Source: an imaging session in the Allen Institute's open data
# A motor cortex neuron that answers the reward it was meant to earn

A mouse was asked to earn water by activating one neuron in its motor cortex. It succeeded on only 16 of 79 trials and did not improve. Yet the chosen neuron was capable of enormous activity. About six seconds after a drop of water, when licking had already stopped, it usually began a train of bursts that ran on for about half a minute. Of all its signal above the task's usual threshold, 99% came in the pauses after rewards (31% of the session), when it could earn nothing.

Three other recorded cells joined it, while eleven grew quieter. In this patch of cortex, one drop of water changed which neurons were active for far longer than it took to drink. Because the next trial could not start until the chosen neuron fell quiet, its activity after rewards held up the task for nearly a quarter of the session.

## The circuit and the task

Layer 2/3 of motor cortex receives input from sensory cortex, frontal cortex and thalamus. Its excitatory cells connect with each other and with the deeper neurons that send commands to the brainstem and spinal cord. A brain-computer interface tests how freely an animal can use this network, by making reward depend on a cell that the experimenter picks, the conditioned neuron.

This four-month-old male mouse carried the slow calcium indicator GCaMP6s in its excitatory neurons. Twenty-four hand-picked sites, 125 µm deep in primary motor cortex, were imaged about 19 times a second through four minutes of rest and 27 minutes of task. Twenty-three behaved like single cells. The other fluctuated continuously, without distinct calcium events, and is left aside. Activity is given as ΔF/F, the rise in fluorescence relative to baseline, so that 1 means a doubling.

Each trial began with a sound cue and a water spout out of reach. Whenever the conditioned neuron's fluorescence passed a threshold, the spout stepped closer. If it travelled about 6 mm within ten seconds, a lick released water. The spout then stayed at the mouth until the next trial, which came after about seven seconds at the earliest and was held back until the neuron had dropped below threshold.

In published work on this task, mice typically improve within tens of trials, and the conditioned neuron increases its activity more than most of its neighbours do. Activity lingering after reward lengthens the pause between trials by about a second as mice learn (Daie and colleagues, 2026, bioRxiv preprint, PMC12991118). The session described here is far from that average. All the measurements below come from this one mouse on one day, and its earlier training is unknown.

## The conditioned neuron bursts long after the water

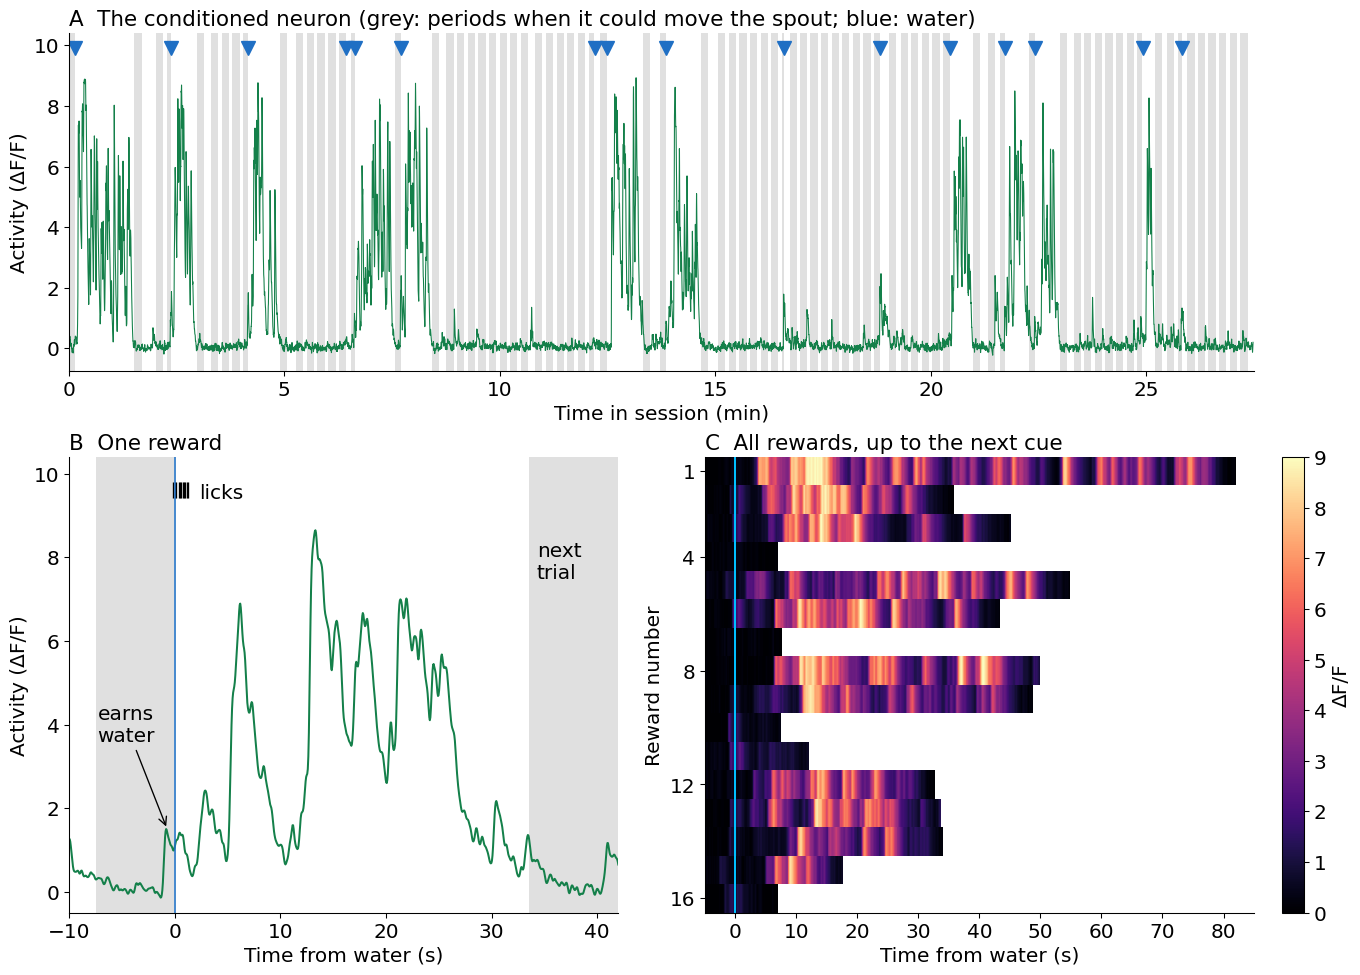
Eleven of the 16 rewards were followed by what I will call an episode: a train of bursts in the conditioned neuron exceeding 4 ΔF/F. None of the 63 missed trials produced one, although the gap after a miss usually lasted under five seconds. The neuron first passed that level a median of 6.4 s after the water (range 3.6 to 10.9 s) and last exceeded it at 37 s (range 13 to 75 s). The licking bout typically ended 1.2 s after the water, and only one episode contained any further contact with the spout.

Each episode's largest burst reached 7.7 to 9.0 ΔF/F, a ceiling so consistent that the indicator may have been close to saturation. By comparison, the neuron never exceeded about 2.2 while it controlled the spout, or 2.4 during the rest before the task. The late activity cannot be the slow fading of one calcium signal, because fresh bursts kept arriving, a median of 4.7 s apart. They were irregular, with the middle half of the intervals between 3.4 and 6.5 s.

Nor did an episode need a burst in the neuron beforehand. Three full episodes followed rewards for which the neuron had produced no clear calcium event, and the size of its activity before reward did not predict the length of the pause (rank correlation −0.15). The burst that earns the water is therefore not the trigger. More probably, something that follows drinking supplies the cell with repeated input.

After an episode, the next cue came a median of 43 s after the water, against about 7 s when the neuron stayed quiet. The pause lasted 36 to 82 s for the first seven episodes and 18 to 34 s for the last four. Declining thirst could explain the shortening, but so, in part, could the gradual dimming of the cell's fluorescence.

## The same neuron does little to earn the water

The mouse won 9 of the first 40 trials and 7 of the last 39. The conditioned neuron produced about one calcium event per minute while it controlled the spout, and about one per minute in the gaps after misses, when it did not. Both rates are below its 2.4 per minute at rest. Its mean activity during trials was 0.09 ΔF/F in the first half and 0.14 in the second, with no reliable trend. Nothing shows that the mouse had learned to call on it at the cue.

Eleven rewards did follow a clear event, with a median size of 1.4 ΔF/F. On the other five, the spout arrived with the cell's signal hardly distinguishable from noise. The experimenter lowered the threshold on about ten trials, which included three of those five.

The task also became harder by accident. The cell's baseline fluorescence fell by a quarter, so the usual threshold went from 37% to 83% above baseline. On missed trials at that setting, the spout took an average of 2.0 steps in the first half and 0.9 in the second, out of the nine needed. A small real improvement could have been hidden.

The timing of the cell's activity suggests another obstacle. In the striatum, dopamine strengthens synapses that were active within roughly the preceding two seconds (reviewed in a 2020 modelling study, PMC7402527). If a similar rule governs this task, the neuron's strongest input arrives on the wrong side of the reward to be reinforced. That is a guess. Sixteen rewards may simply have been too few.

## Drinking sets off an ordered sequence of cells

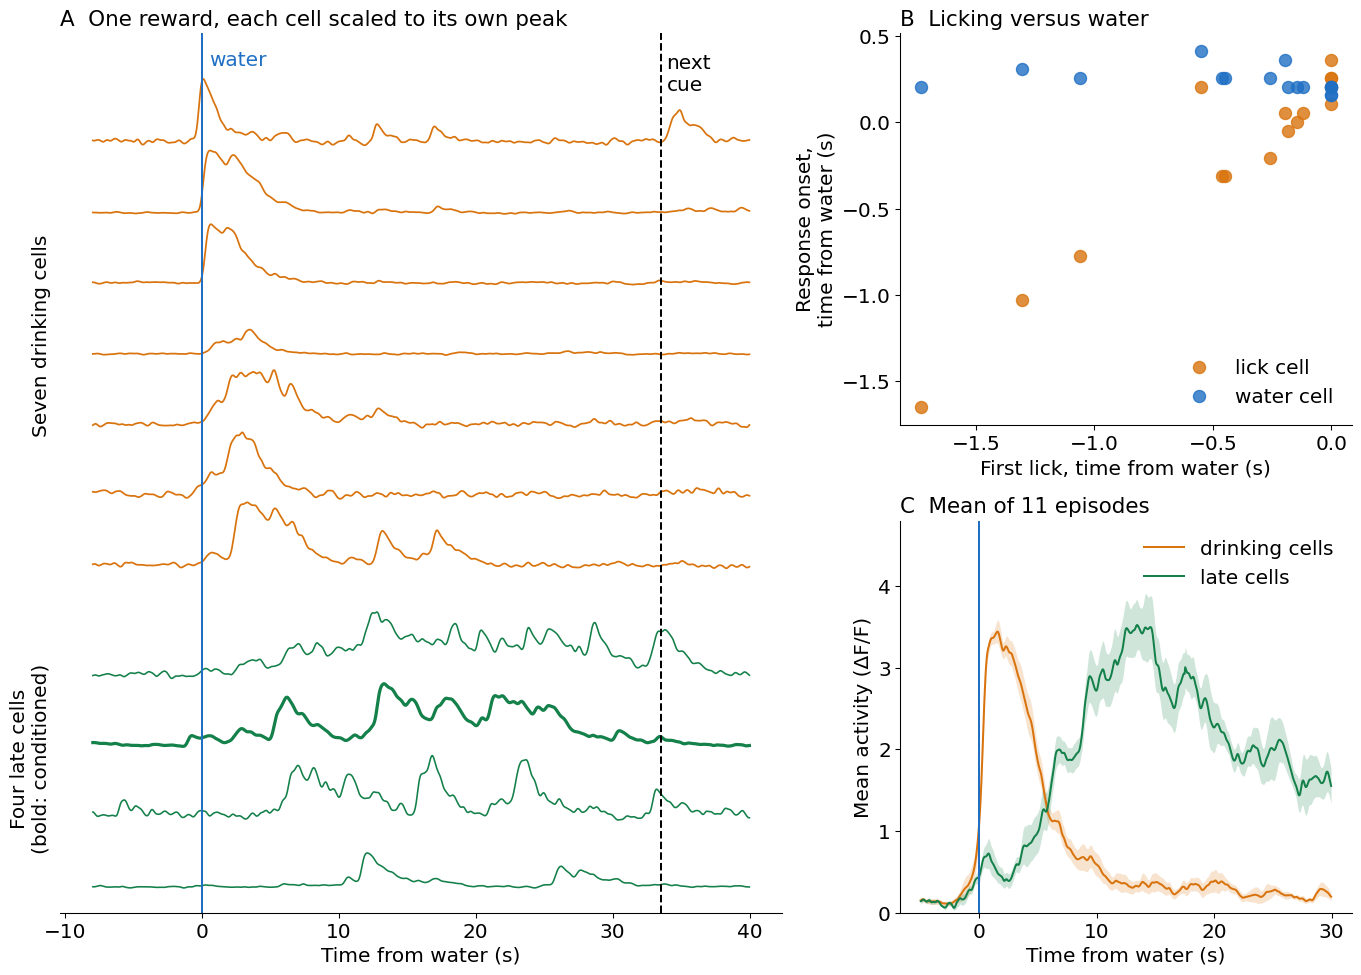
The conditioned neuron comes near the end of a longer sequence. Seven other cells responded strongly around the time of drinking, each on at least 13 of the 16 rewards. The first reached half of its peak 0.3 s before the water, as the spout closed in. Five followed between 0.1 and 1.1 s after the water, and the seventh at 2.4 s. Four late cells, including the conditioned neuron, then reached half of their peaks between 4.7 and 9.2 s. The average order was almost identical on odd and even rewards (rank correlation 0.98), although in single episodes three of the late cells took turns to lead.

The two strongest drinking cells look alike on average, both reaching about 8 ΔF/F, but they follow different things. The mouse sometimes touched the spout with its tongue up to 1.7 s before water was available. One cell moved its onset with that first lick, second for second (slope 1.0, correlation 0.95), starting about 0.2 s after contact. The other ignored the dry licks and started 0.2 s after the water, with a scatter of only 0.07 s across rewards.

One missed trial gave an independent check, because the mouse licked three times and got nothing. The lick cell reached 6.8 ΔF/F. The water cell reached 0.35, against its usual 8.5. Three more of the drinking cells also stayed near baseline.

Cells in one small field therefore separate reaching with the tongue from what happens once liquid arrives. The water cell need not represent the reward itself. In five episodes it burst again, to between 2 and 7 ΔF/F, with no fresh water and no contact with the spout, so it may follow a movement or sensation of the mouth. The sequence most plausibly follows the successive actions and sensations of drinking, and its order is no evidence that each cell drives the next.

## The late cells share a state but burst at different moments

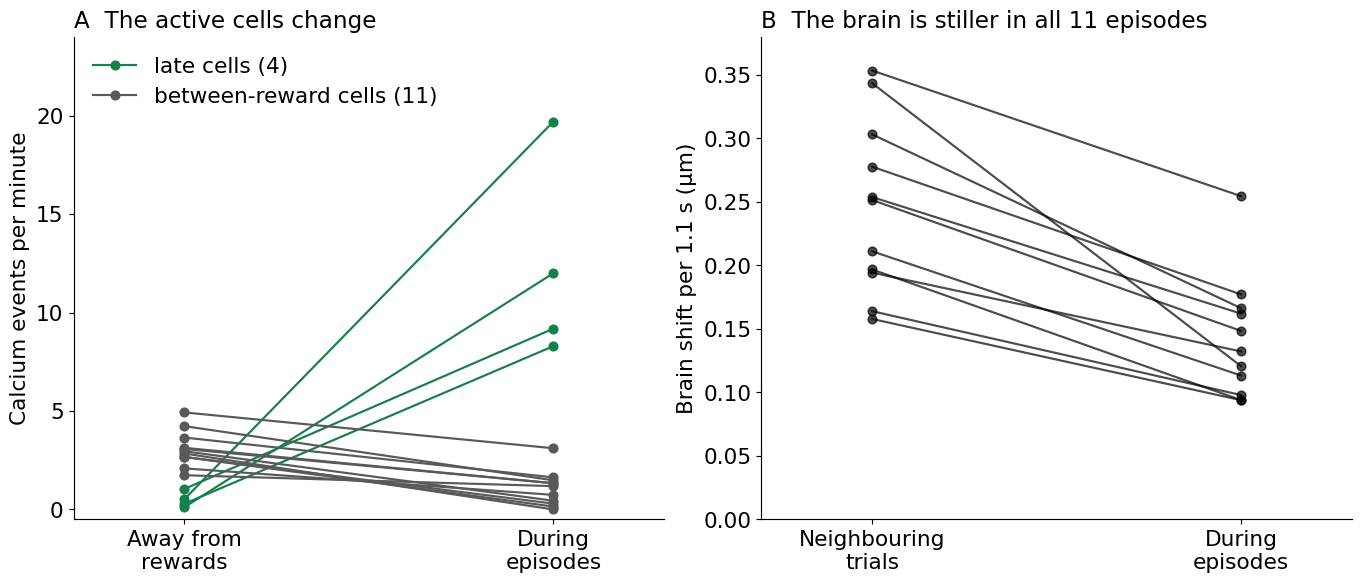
Away from rewards, the four late cells were nearly silent, averaging 0.5 calcium events per minute. During episodes they averaged 12, a rise of about 25-fold. All three partners of the conditioned neuron were above their usual level in every episode, and were clearly raised 7 to 17 s after water when all 16 rewards were averaged. Partners also burst strongly after two of the five rewards without an episode, so they do not depend on the conditioned neuron's bursts.

Across the whole task the four looked like a tight group, with pairwise correlations of 0.40 to 0.69. Most of that came from switching on and off together. Within episodes their correlations were only 0.07 to 0.34, and at rest, when they were seldom active, −0.05 to 0.14. One partner tended to rise about a quarter of a second before the conditioned neuron. The other two rose together more often than chance, but not with the conditioned neuron. These are separate cells with their own timing, and not one cell measured several times.

This pattern fits a common slow input that makes all four excitable, with faster and partly separate inputs deciding when each fires. It fits less well with a small, strongly interconnected group that ignites as a unit. A strong correlation over a whole session can evidently arise between cells that seldom burst at the same instant.

## Other cells quieten, and the brain grows still

Eleven cells that were active between rewards went the opposite way. Their average rate fell from 3.1 events per minute to 1.1 during episodes. The group was below its usual rate in all 11 episodes, and the fall was individually clear in seven cells. Which sites rose and which fell was consistent between odd and even rewards (rank correlation 0.90).

Local inhibition recruited by the late cells could produce this, but there is a simpler reading. The same eleven cells averaged only 1.6 events per minute during the rest before the task. Much of their quietening may reflect the absence of cues, spout movements and attempts to respond.

The late bursts are very unlikely to be an artefact of movement. Sideways shifts of the brain, sampled about once a second, averaged 0.14 µm during episodes, against 0.25 µm in the neighbouring trials and 0.29 µm across all time away from rewards. Every episode was stiller than the trials around it. Nor did the whole field brighten: the baseline fluorescence of the other 19 cells was essentially unchanged (median −1%).

Stillness alone did not activate the late cells either. In nearly three minutes of equally still periods away from rewards, the conditioned neuron averaged 0.08 ΔF/F, against 3.7 in episodes. Waiting without water was also insufficient. On eight missed trials, each directly after an episode, a programmed interval of 7 to 18 s extended the pause, and the neuron stayed below about 0.8.

What, then, was the mouse doing? Uninstructed movements account for activity in many parts of the mouse brain (Wang, Kurgyis and colleagues, 2025, Nature Neuroscience, PMC12779545). The still brain argues against vigorous grooming or struggling, but leaves room for small movements of the jaw, tongue or paws. One clue points towards the mouth. Five of the seven drinking cells fired intermittently during episodes, and the last cell in the drinking sequence tended to rise together with the conditioned neuron's bursts (correlation 0.43, where chance stayed below 0.1). My best guess is a quiet routine that follows drinking, such as repeated mouthing or swallowing, or a posture held at the nearby spout. A slow internal signal of recent reward remains possible.

## The late state fades around the next cue

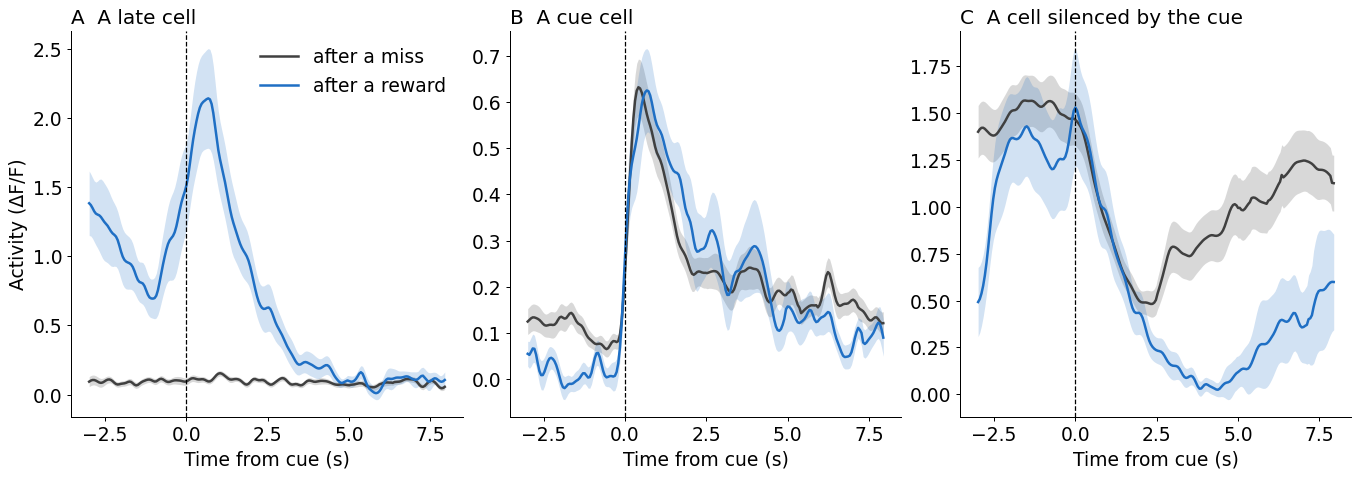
The conditioned neuron was bound to be quiet when a trial began, because the task waited for it. Its partners were under no such rule, yet two had fallen to less than half their episode level by the last four seconds of the pause. The third was still elevated then in all 11 episodes, and often gave a final burst. It rose by more than 0.3 ΔF/F around 11 of the 16 cues that followed a reward, against about a third of arbitrary moments within episodes, and it ignored cues after a miss. Within five seconds it was back at baseline (panel A).

The new trial may cut the state short, but the timing does not show that it does. At seven of the 16 cues, this partner was already rising before the spout withdrew or the sound came. After an episode, the cue always arrived 5 to 8 s after the conditioned neuron's last large burst, so a state running down by itself would end at about the same moment. After the five rewards without an episode, the next trial began at 7 to 12 s, about when one would be getting under way. Either the trial forestalled the bursts or none were coming.

If trials do end the state, the apparatus closed an unintended loop. Bursts postponed the next trial, postponement left the mouse undisturbed with the spout at its mouth, and that allowed more bursts. This remains a guess, since the cue never came in the middle of the conditioned neuron's strong bursting.

## One cell reports the cue, and another may reflect the last trial

The poor performance did not arise because the cue failed to reach this cortex. One of the between-reward cells responded to 75 of 78 trial starts, by about 0.5 ΔF/F (panel B). Its response was much the same after a reward and after a miss (0.54 and 0.48), and it did not fade over the session. The sound was enough, for the cell responded on all 24 trials when the spout was already at its starting point. When the spout withdrew just before the sound, the cell rose about 0.15 s earlier, so it probably signals abrupt events more generally.

The one remaining cell, the busiest between rewards, did the reverse. Its signal fell after 71 of 78 cues, from 1.5 to 0.5 ΔF/F on average, and it was almost silent during drinking. After a miss it began to recover within about three seconds of the cue. After a reward it stayed low for longer (panel C), averaging 0.4 over the rest of the trial against 1.1. That difference survives allowance for time in the session and spout movements (p = 0.01), but as one comparison among 24 sites it is only suggestive.

This cell produced about 11 events per minute at rest, under 5 in the first third of the task, and about 12 thereafter. It behaves like a cell that fires when the animal is idle and is inhibited when the animal attends or acts. If so, the mouse disengaged as misses accumulated, and each reward briefly renewed its interest. Without a measure of arousal, that remains a guess.

## What the session adds

In this mouse, the recorded cells passed through three patterns of activity: one during mostly fruitless trials, a sequence of a few seconds during drinking, and a late state that lasted tens of seconds. The conditioned neuron belonged to the last. A highly active cell may still be a poor handle for learning, if the circumstances that drive it arise only after success.

The sample is small and hand-picked, so four late cells in 23 is no estimate of how common such cells are. The signals include some light from surrounding tissue, and neither cell positions nor video were available. The programmed interval after every trial was reserved for blue light, and the mouse had received an unidentified viral injection. The records do not show whether any light was delivered. The interval produced no clear response after misses, but it usually fell 2 to 5 s after water, just before episodes began, so an interaction with reward cannot be excluded.

Two simple experiments would separate the explanations. Free water outside the task, with the face filmed, would show whether drinking alone starts the late state and what movements go with it. Withdrawing the spout silently at random times would show whether the state runs its own course or lasts only while the mouse is left undisturbed.

